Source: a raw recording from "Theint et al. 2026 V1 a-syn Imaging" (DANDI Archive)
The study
The authors inject primary visual cortex (V1) of Thy1-jRGECO1a mice with alpha-synuclein pre-formed fibrils, which seed aggregates like those of Lewy body dementias, or with a control solution. They image the awake mice through a cranial window over the following months, testing how this pathology affects spontaneous and visually evoked activity.

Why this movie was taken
It is one of many recordings in the collection, a spontaneous session (spont-02) of mouse 14, labelled male, 7 months after injection. The file does not say whether it received fibrils or control. The mouse is awake and head-fixed before a black screen; no stimulus is given. Two-photon imaging of upper-layer V1, depth not stated. jRGECO1a brightens when neurons and their processes fire; it does not report aggregates. Left: fluorescence, fixed contrast. Right: dF/F of the same field against each pixel's 30th percentile in this clip, 0% black to +60% white; faint flickering grain is photon noise. Excerpt of raw frames 452-1051 of 3000 (10 Hz), 4 averaged per frame: 150 frames, 0.4 s apart, 0 to 59.6 s. Pixels 1.1 µm. Aligned in plane and smoothed; motion in depth and bleaching are uncorrected. Brief events are blurred by averaging. The view may be rotated or mirrored.

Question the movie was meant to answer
What spontaneous activity, if any, occurs in this field without visual stimulation, and where and when?

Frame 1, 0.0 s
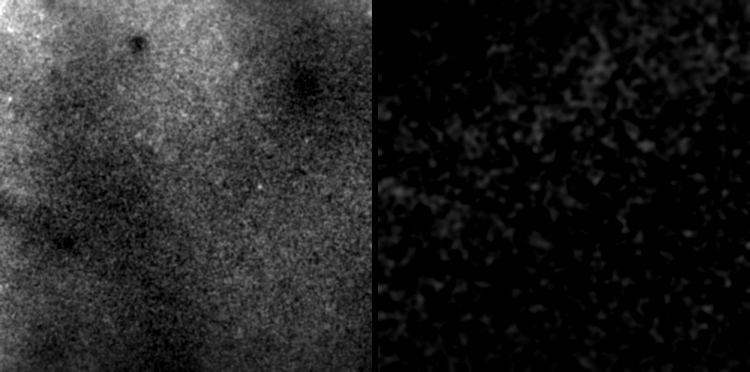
The tissue is upper-layer visual cortex of an awake mouse, where Thy1-driven jRGECO1a is expressed mainly in excitatory pyramidal neurons. When these cells fire, calcium enters through voltage-gated channels, binds the sensor and brightens it within a fraction of a second; in V1 of Thy1-jRGECO1a mice the signal then halves in roughly 110 to 180 ms (PMC6181368), so a short burst should fade within one or two of the 0.4 s steps here. Without a visual stimulus, V1 is still driven by recurrent connections and by inputs tied to arousal and movement, so activity could appear as isolated flashes in single cells or as a shared rise across the neuropil, the dense felt of dendrites and axons. The study asks whether seeded alpha-synuclein pathology changes such activity, but this mouse's treatment is unknown and the sensor cannot show aggregates.

At this moment the network looks quiet. Diffuse fluorescence, probably neuropil, fills the field with a few bright puncta and no clearly outlined cell bodies, so the plane may lie among superficial dendrites. Some puncta may be lysosomes, where jRGECO1a is known to accumulate without responding to calcium (PMC4846379). The dark round spots and broad dim bands are probably blood vessels and the shadows they cast. The dF/F shows only faint grain, with no cell-shaped transient.

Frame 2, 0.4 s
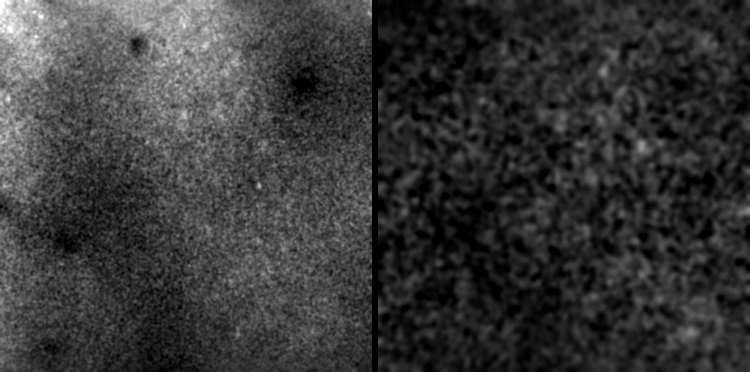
The tissue brightened almost everywhere within 0.4 s, by about 9%, which could be a shared rise in neuropil calcium. The low dF/F grain now covers most of the field, including areas that were black before, and no soma-shaped or dendrite-shaped transient stands out. A few slightly brighter patches are too faint to call local firing from one frame.

The anatomy does not settle the cause. The vessels show no darkening relative to their surroundings beyond what photon noise allows, and the small mid-field punctum remains in focus, so nothing here demonstrates a shift in depth, although a small one cannot be excluded. The light inside the vessel shadows comes from tissue around and above them, since blood carries no sensor, so it should rise and fall with the neuropil. A real neuropil event could fade as fast as within the next step, because the sensor clears quickly.

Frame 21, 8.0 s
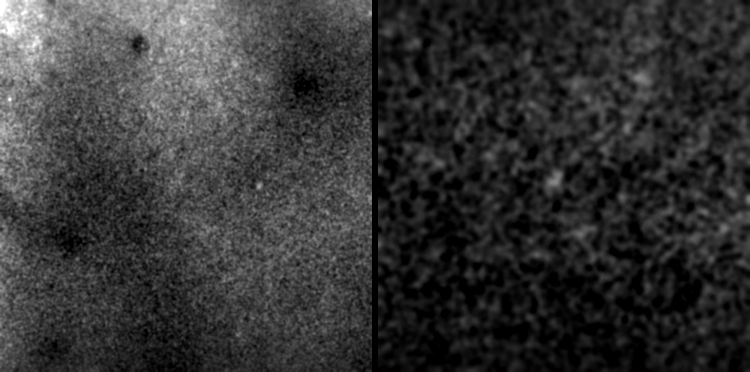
The cortex is mainly occupied by a weak level shared by most of the field, with one brief local candidate. The low dF/F persists to 2.8 s, dips slightly by 4.0 s, falls to about a third by 5.6 s, returns widely by 6.8 s, drops at 7.6 s and is partly back at 8.0 s, weaker in the half away from the sharp round vessel. Shared neuropil input that waxes and wanes with arousal could do this. Small changes of the vessels and mid-field punctum stay within photon noise, so they give no independent sign that the tissue moved in depth.

Between the lower vessel and the field centre, a small structure brightens by about a quarter at 4.4 to 4.8 s, faintly raised at 4.0 s and gone by 5.6 s. It could be a dendrite or part of a cell taking up calcium and clearing it.

A compact dF/F spot at 6.8 s beside the punctum and another near the field centre at 8.0 s are each one step long. That is long enough for a short burst with this fast sensor, but a single appearance remains unproven.

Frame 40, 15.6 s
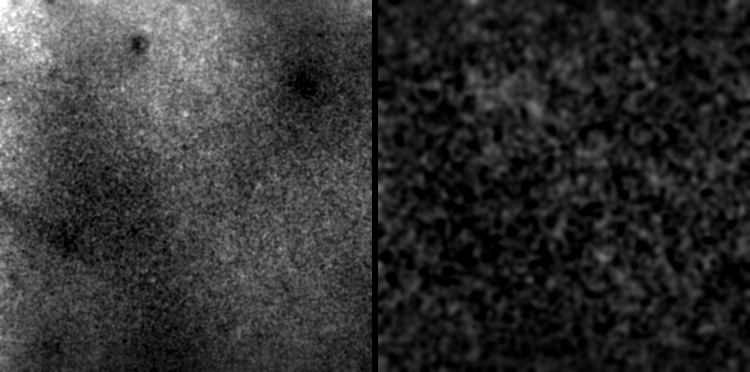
The weak field-wide level keeps rising and falling, and a few small structures flash briefly within it. The dF/F falls almost to baseline by 10.4 s, is broad again at 10.8 to 11.2 s, collapses by 11.6 s, recovers at 13.2 s, is low at 14.4 s and partly back at 15.6 s. Falls within 0.4 s are compatible with this sensor's clearance after shared neuropil input, so timing does not separate activity from depth movement.

A small structure at the top edge, between the two upper vessels, brightens locally by nearly a fifth at 11.2 s, on top of a shared rise, with only a weak trace one step before and little after. Another, beyond the mid-field punctum on the side away from the upper vessels, brightens by about a quarter at 15.2 s in both fluorescence and dF/F. Each could be brief firing in a process or the edge of a cell; recurrence at the same place would strengthen that.

The mid-field punctum is at its brightest from 14.0 to 14.8 s. The spots at 8.0 and 9.2 s are lost by the next samples, and a broader patch between the vessels at 15.6 s needs to persist or recur to count.

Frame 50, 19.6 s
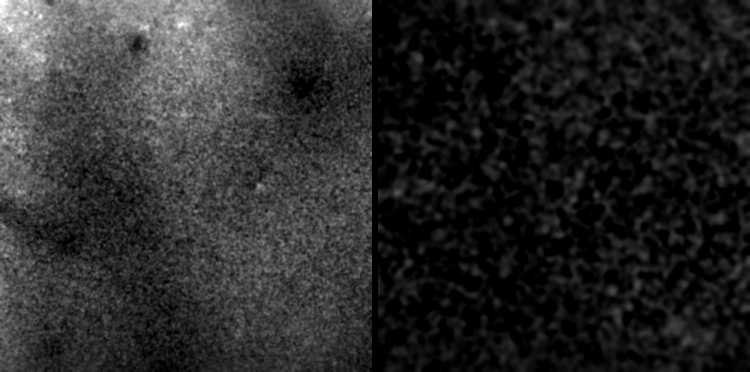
A small neuronal structure near the centre of the field gives the clearest candidate calcium transient so far. It starts faintly at 16.0 s, rises about 37% above its surroundings at 16.4 s, remains bright at 16.8 s in nearly the same place, weakens at 17.2 s and is gone by 17.6 s. At its brightest it is roughly 11 µm across, the size of a small cell body or the cap of one just grazed by the plane, though a thick dendrite is possible. Because the sensor clears in a few tenths of a second, a course of about one second suggests firing that continued over more than one step. It occurs without a jump in the surrounding neuropil, so it is not part of a field-wide rise.

The top-edge site that flashed at 11.2 s is weakly raised again at 16.8 s, too faint to count alone. The mid-field punctum and vessels change no more than photon noise allows around this time, so they do not suggest that depth movement carried the central structure into view, although movement is not excluded.

The weak shared level rises by 17.2 s, dips at 18.0 s, rises again at 18.8 s and is low at 19.6 s. The patch between the vessels at 15.6 s did not persist, so it does not count as an event.

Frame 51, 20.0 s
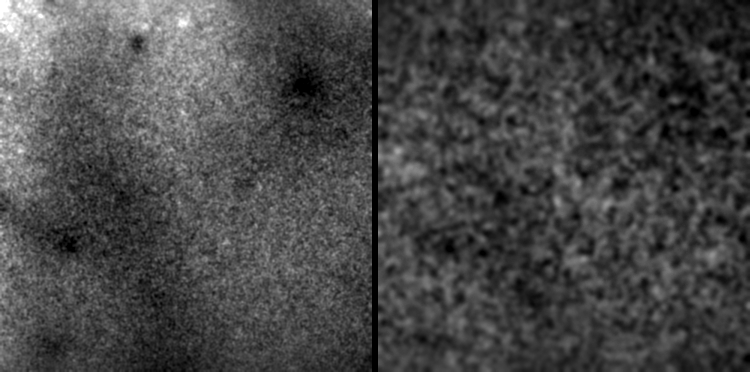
The cortex brightens almost everywhere within 0.4 s: fluorescence rises by about 12%, taking dF/F from a low level to a broad, moderate rise with no cell body or dendrite standing out. A synchronous neuropil calcium rise could start this fast, and in mouse V1 neuropil is known to fluctuate coherently over at least 200 µm (PMC5519560). A shift of the brain in depth remains possible, but the anatomy does not show one: the vessels keep their contrast, and the mid-field punctum becomes hard to see mainly because its surroundings brighten. A stable punctum that does not respond to calcium would fade in just this way.

The light in the vessel shadows rises with the tissue; they look low in dF/F because dim areas are damped in that display. Such proportional scaling fits a shared neuropil signal seen partly as scattered light, and equally anything else that changes the whole field's brightness. Movement and arousal often coincide in awake mice, so a mixture is possible. Slightly brighter specks near the centre barely exceed the grain and do not establish recurrence of the 16.4 s transient.

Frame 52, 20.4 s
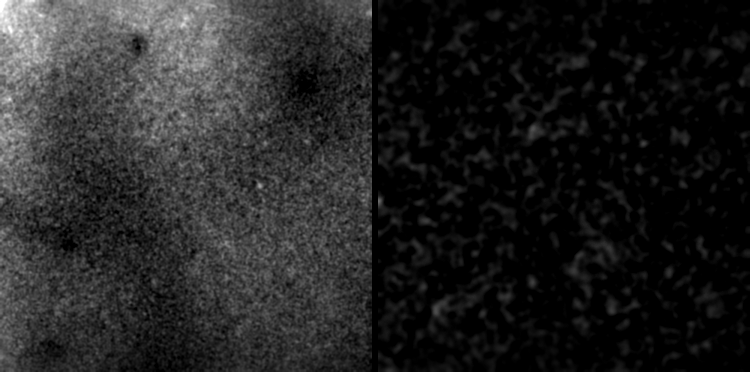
The field-wide rise at 20.0 s collapses within one 0.4 s step, leaving the cortex at or slightly below its level before the rise. dF/F falls from a broad, moderate level to sparse grain almost everywhere, a drop of about 13% in fluorescence. This speed does not rule out calcium: in Thy1-jRGECO1a mice the signal halves in about 110 to 180 ms (PMC6181368), so a brief, synchronous neuropil event could be largely cleared by now. It does mean that any shared input was short. A rapid depth excursion and return would look the same.

The anatomy does not choose between them. The vessels show no change in contrast beyond photon noise, and the mid-field punctum stands out again once its surroundings have dimmed, as a stable punctum that does not follow calcium should.

No cell body or dendrite shows a convincing transient. A few compact dF/F specks remain slightly above the grain, but they are too weak to count as firing from this moment alone.

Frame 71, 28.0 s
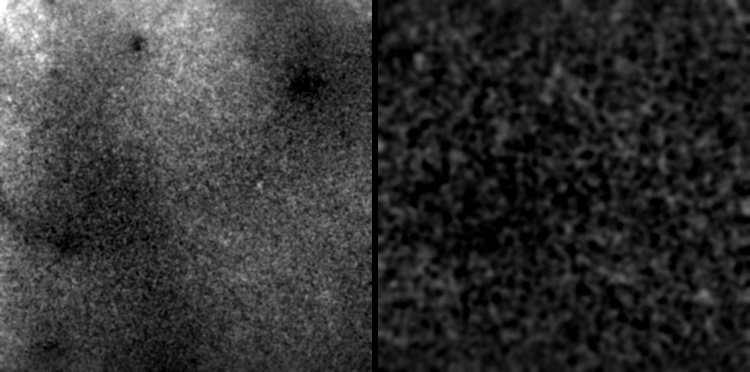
The cortex continues its weak, shared fluctuation, with one better-supported local brightening. dF/F falls almost to baseline by 21.6 s, returns weakly by 22.8 s, is broad at 24.0 s, drops at 25.6 s, nearly vanishes at 26.4 s, recovers partly at 26.8 s and is widespread again at 28.0 s. Neuropil calcium could follow such a course, and neither the vessels nor the mid-field punctum changes beyond photon noise, so depth movement is possible but not shown.

Beyond the mid-field punctum, on the side away from the upper vessels, a small structure rises at 27.2 s, reaches about a quarter above its surroundings at 27.6 s and is fading at 28.0 s. A rise and decay in place over about a second fits calcium entering a dendrite or part of a cell and being cleared.

A small structure near the brightest corner is slightly raised in dF/F at 24.0, 25.6 and 28.0 s, near visible puncta. Repeated dendritic calcium entry is possible, but the signal is weak and its place varies a little. The central site active at 16.4 s shows no convincing recurrence.

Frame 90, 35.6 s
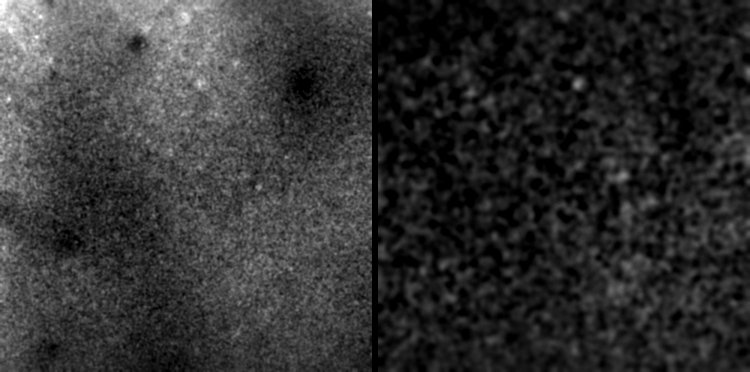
The neurons give several brief local flashes in this interval while the weak shared signal becomes uneven across the field. The strongest lies in the brightest corner at 28.4 s, about a fifth above its surroundings, with a weaker trace at 28.8 s. Another sits against the small top vessel at 31.6 s and is nearly gone within two steps. Both are compact, so a dendrite or part of a cell firing a short burst is plausible, although bright tissue drifting into the plane is not excluded.

The shared dF/F falls to 30.4 s, leaving mainly the half away from the small vessel raised. It favours the opposite half at 32.0 s, broadens at 33.2 s, nearly vanishes at 34.4 s and returns at 35.6 s. Regional neuropil input could do this, but so could tissue tilting or moving in depth.

A small structure between the two upper vessels brightens at 35.2 s and again at 35.6 s in the same place, possibly a dendrite taking up calcium. The top-edge site seen at 11.2 s is also raised at 35.6 s, which begins to look like recurrence. A second spot near the mid-field punctum and a broader patch beyond it remain tentative.

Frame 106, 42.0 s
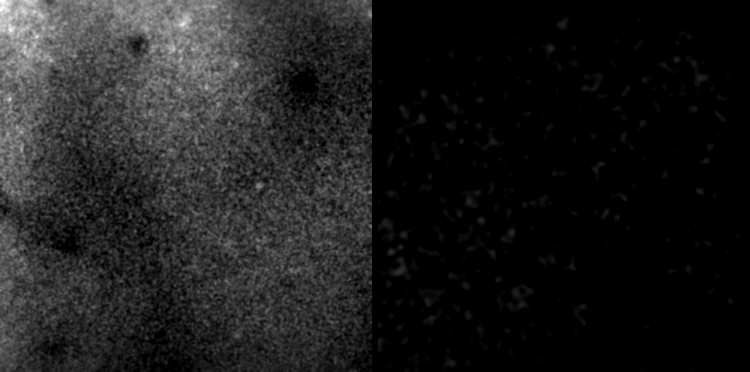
A small structure at the top edge, between the two upper vessels, brightens repeatedly and becomes the best candidate for local firing so far. It peaks at 36.0 s, about 19% above its surroundings, weakens at 36.4 s, brightens again at 36.8 s and is lost by 37.2 s, in the place that flashed at 11.2 s. Two peaks within a second fit two bursts of calcium entry, each cleared quickly. The second comes as the field is falling, so the shared level does not explain it.

Other sites flash once. One near the small top vessel rises nearly 30% at 36.4 s, and a slightly elongated structure between that vessel and the field centre brightens at 38.0 s; each is nearly gone a step later. A weaker spot at 40.8 s beyond the mid-field punctum lies where one stood at 27.6 s. Pieces of dendrite are plausible, but these remain less certain.

The shared dF/F falls from 36.0 s, is almost gone by 37.2 to 37.6 s, returns weakly at 38.8 s with an emphasis on the side away from the small vessel, stays weak through 40.8 s and is near zero at 42.0 s. The vessels and punctum give no clear sign of movement. The spot between the vessels at 35.6 s is lost by 36.8 s.

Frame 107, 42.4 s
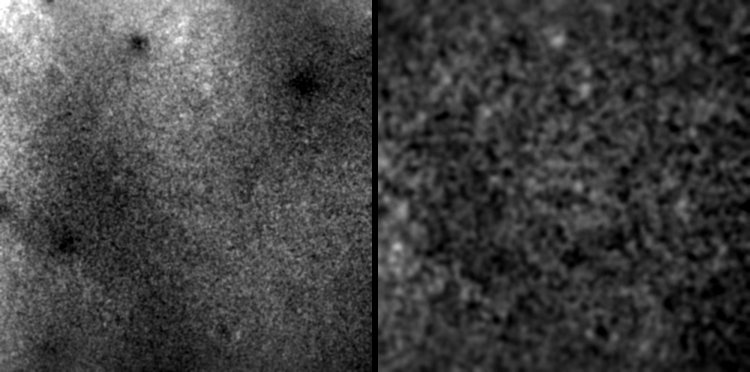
The cortex brightens across almost the whole field within 0.4 s, by about 19%, the largest single step so far, with dF/F going from almost nothing to a broad, moderate rise. Shared neuropil calcium could start this quickly. A depth shift is also possible, but the anatomy does not demonstrate it: the small top vessel has, if anything, slightly less contrast, the others keep theirs, and the mid-field punctum becomes hard to see as its surroundings brighten. Arousal-linked input would suit a rise shared by the whole field, but no measure of arousal accompanies it.

The rise is not uniform. The neuropil at the edge beside the lower vessel gains about twice as much as the rest relative to its usual level, which could be stronger local input there or brighter tissue entering the plane. A compact structure near the top bright puncta also stands nearly a fifth above its surroundings, possibly a dendrite or part of a cell firing with the shared event. Neither outlines a cell body, so persistence or recurrence is needed. The central site active at 16.4 s shows no convincing recurrence.

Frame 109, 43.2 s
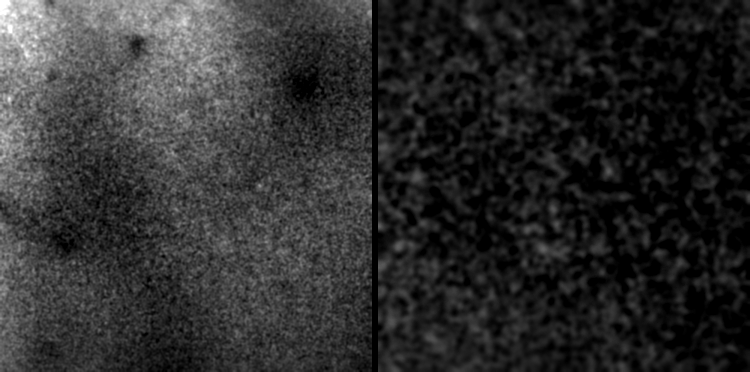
The cortex loses the shared rise gradually, with less than half of it gone by 43.2 s. dF/F drops first on the side away from the lower vessel, stays high around that vessel and toward the brightest corner at 42.8 s, and is weak but still diffuse at 43.2 s. This is much slower than the collapse at 20.4 s and slower than the sensor's own clearance, so if the signal is calcium, neuropil input must have continued and tapered off, ending earlier in one region. Tissue tilting back in depth could give a similar gradient.

The vessels keep their contrast through this decline, and the mid-field punctum stands out more as its surroundings dim, so the anatomy does not favour movement.

The patch beside the lower vessel stays almost as bright at 42.8 s as at 42.4 s, about 11 percentage points above the field, and is still raised at 43.2 s. Persisting while the rest declines makes it a good candidate for regional neuropil activity. The compact structure near the top is nearly gone by 42.8 s, as a short burst would be with this fast sensor, but it was seen only once.

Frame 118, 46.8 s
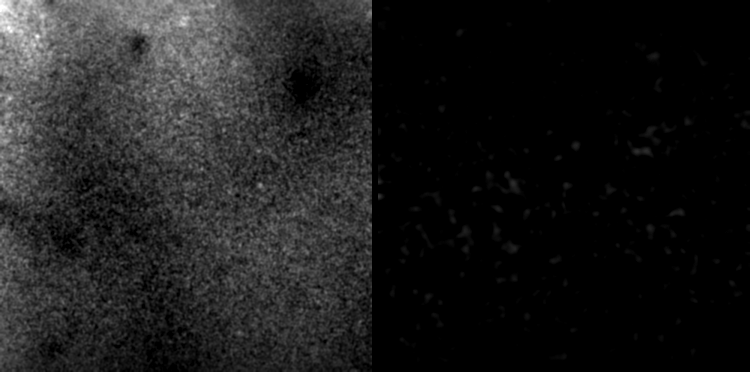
The cortex settles toward its lowest shared level so far, with one weak rebound and no convincing firing of a single neuron. dF/F thins by 44.0 s, is almost absent at 44.4 s, recovers modestly across most of the field by 45.6 s, and is nearly gone again at 46.4 and 46.8 s. Counted from 42.4 s, the shared rise took about 2 s to disappear, far longer than the sensor needs to clear calcium, so a neuropil explanation requires input that faded gradually. A slow return of tissue in depth would also fit, but the vessels and the mid-field punctum show no consistent change between the two troughs.

At 45.6 s a weak compact dF/F spot beyond the mid-field punctum matches a small bright structure, possibly a dendrite taking up calcium. It is only slightly above the noise, and drift through the plane is as likely.

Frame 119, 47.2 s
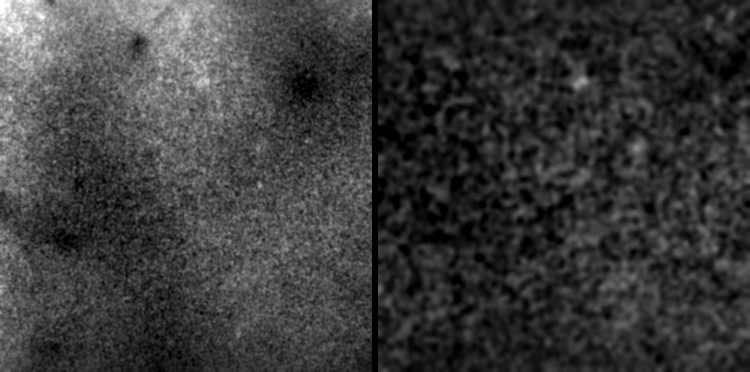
The cortex goes from one of its lowest shared levels to a broad rise within 0.4 s, about 16% in fluorescence and nearly as large a step as at 42.4 s, with dF/F lifted almost everywhere. The mid-field punctum stays visible and no vessel changes its contrast beyond photon noise, so a large depth shift is not evident and shared neuropil calcium is a fair explanation, though not a proven one. The lower vessel's surroundings look weakest partly because dim areas are damped in the dF/F display.

A compact dF/F spot between the two upper vessels stands about a fifth above the shared level and matches a small bright structure in the fluorescence, probably a piece of dendrite or part of a cell. It lies at the site that brightened at 35.2 to 35.6 s, so this may be repeated calcium entry, although the same bright process returning to the plane would look alike. A fainter spot between it and the mid-field punctum is weaker evidence.

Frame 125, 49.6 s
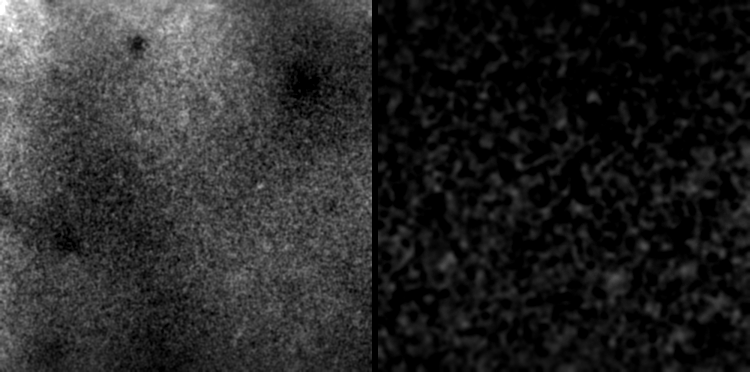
The neuropil now shows a regional rise that lasts longer than one step. After the broad rise at 47.2 s has lost less than half of its height by 47.6 s, dF/F climbs at 48.4 s in a diffuse area around the mid-field punctum and on its side away from the upper vessels, a few percent more than the field. The same pattern remains at 48.8 s, leaves a weak trace at 49.2 s and is gone by 49.6 s. Shared input to local dendrites and axons, followed by calcium clearance, would fit this course. The vessels and punctum change little, which argues against a large depth shift, but smaller movement or tilt remains possible.

Two small structures flash at 48.8 s. One near the edge below the brightest corner rises nearly 30%, with weak traces one step before and after, and is the clearer. The other is the top-edge site that was active at 11.2, 36.0 and 36.8 s, now raised by about 16% and gone by 49.2 s. Brief calcium entry is the simplest reading, especially for a site that recurs. The spot between the vessels at 47.2 s fades by 47.6 s, as fast as this sensor can clear a short burst.

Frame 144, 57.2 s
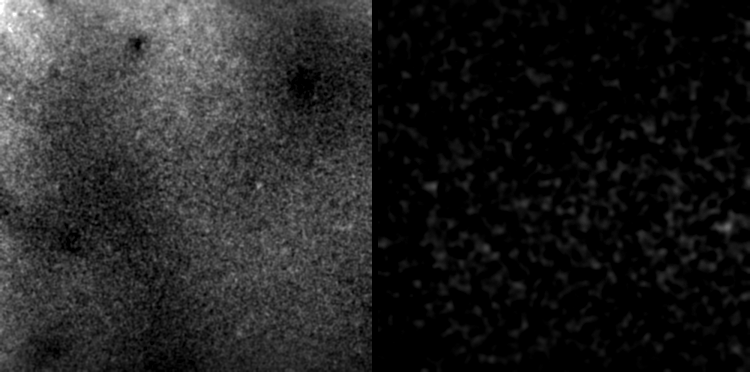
A small neuronal structure at the top edge, between the two upper vessels, is the strongest candidate for local firing. It brightens by about 22% at 53.2 s, stays bright at 53.6 s, fades at 54.0 s and is lost by 54.8 s; it then rises again at 55.6 s, peaks at 56.0 s and is nearly gone by 57.2 s. Each episode outlasts the sensor's clearance, so firing probably continued for most of a second. It is about 12 µm across, like a small cell body or a thick dendrite cut across, and lies where earlier flashes occurred at 11.2, 36.0, 36.8 and 48.8 s. The field is high at 53.2 s but low at 56.0 s, so the shared level does not explain it.

The central site active at 16.4 s also brightens at 53.2 s, about 21%, though more briefly. Another structure some 40 µm from it brightens at 51.2 and 51.6 s, when the field is low.

The shared signal falls to its lowest level at 52.4 s, jumps about 16% by 52.8 s, holds to 53.6 s and partly subsides at 54.0 s. Sustained neuropil input would suit that plateau; depth movement is not excluded, but no consistent change in the vessels accompanies it. A spot beside the far edge at 57.2 s is still within the noise.

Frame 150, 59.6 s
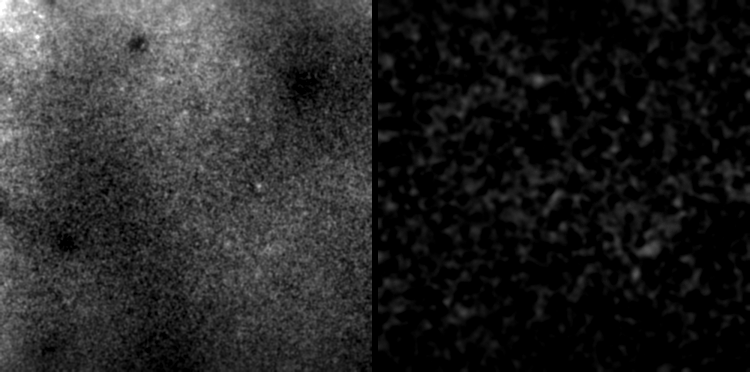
The cortex ends the excerpt with the same weak, shared fluctuation and no new neuron whose firing is certain. dF/F rises at 57.6 s, mainly in the half beyond the mid-field punctum, and is almost gone by 58.0 s. With a sensor that halves its signal in under 0.2 s in these mice, that fall is fast enough for calcium clearance, so it does not by itself point to depth movement. The small structure beside the far edge rises above the noise only at 57.6 s; brief dendritic calcium entry is possible, but its surroundings rise and collapse with it.

After low levels to 59.2 s, a small patch beyond the punctum brightens weakly at 59.6 s. The field pattern resembles the regional rise of 48.4 s only loosely, and the clip ends before its decay can be followed, so it does not count as a recurrence. Local firing in this minute is therefore sparse and brief, with the top-edge site, active at 11.2, 36.0, 36.8, 48.8, 53.2 to 54.0 and 56.0 s, the best candidate and the central site next.

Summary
Pyramidal neurons in upper-layer V1 report firing when calcium enters and brightens jRGECO1a, whose signal halves within about 0.2 s in these mice (PMC6181368). In this awake mouse, diffuse fluorescence, probably neuropil, rose and fell weakly across the field throughout the minute. No cell body was clearly outlined. Mean fluorescence also declined by about 6%, which makes early rises look slightly larger in dF/F.

The largest fast rises came at 42.4, 47.2 and 52.8 s (16 to 19% in one step), with smaller ones at 0.4, 6.8, 10.8 and 20.0 s. The 20.0 s rise collapsed by 20.4 s, which calcium clearance allows; the 42.4 s rise faded over about 2 s, so any neuropil input behind it must have tapered off. Vessels kept their contrast and rose in proportion with the tissue, so depth movement is possible but not shown.

Small structures flashed briefly. A top-edge site brightened at 11.2, 36.0, 36.8, 48.8, 53.2–54.0 and 56.0 s, and a central one at 16.4–16.8 and 53.2 s. Single strong flashes came at 28.4, 36.4 and 48.8 s. Regional neuropil stayed raised beside the lower vessel at 42.4–42.8 s and around the mid-field punctum at 48.4–48.8 s.

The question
The movie answers the question partly. Sparse, brief local activity probably occurs without a visual stimulus, mostly in the brighter upper half of the field. The best candidate is the top-edge site, because it recurs in place at both high and low field levels. The central site is next: at 16.4 s it brightened without a field-wide jump and faded within about a second. About forty local flashes stood clearly above the grain, some four times what noise alone gives, but most were seen once and lasted one step. The field-wide fluctuation may be shared neuropil calcium, movement, or another change in overall brightness; the clip cannot separate them. Nothing here shows whether the mouse received fibrils or whether pathology altered activity.

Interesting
1. The top-edge and central sites, each roughly 11–12 µm across at their brightest, brightened together at 53.2 s during a field-wide rise, but separately at other times. They may be two cells or thick dendrites that sometimes share input. Confidence is moderate for the top-edge site and low for the coincidence. Testing both across all 3000 frames, with a calcium-independent fluorophore as a movement control, would help.

2. The mid-field punctum stayed in place and did not rise with the field. It may be a lysosome, where jRGECO1a is known to accumulate without responding well (PMC4846379). Confidence is low to moderate. Lysosome staining in the same tissue would test it. Comparing the field signal with running, pupil size and depth estimated from a z-stack could separate movement from arousal-linked calcium.

3. No neuronal cell body was clearly outlined. The plane may lie in superficial dendrites, or expression may be weak or cells few. The first seems likeliest, with moderate confidence. A z-stack through layer 2/3, followed by histology for neurons and sensor expression, would distinguish these.

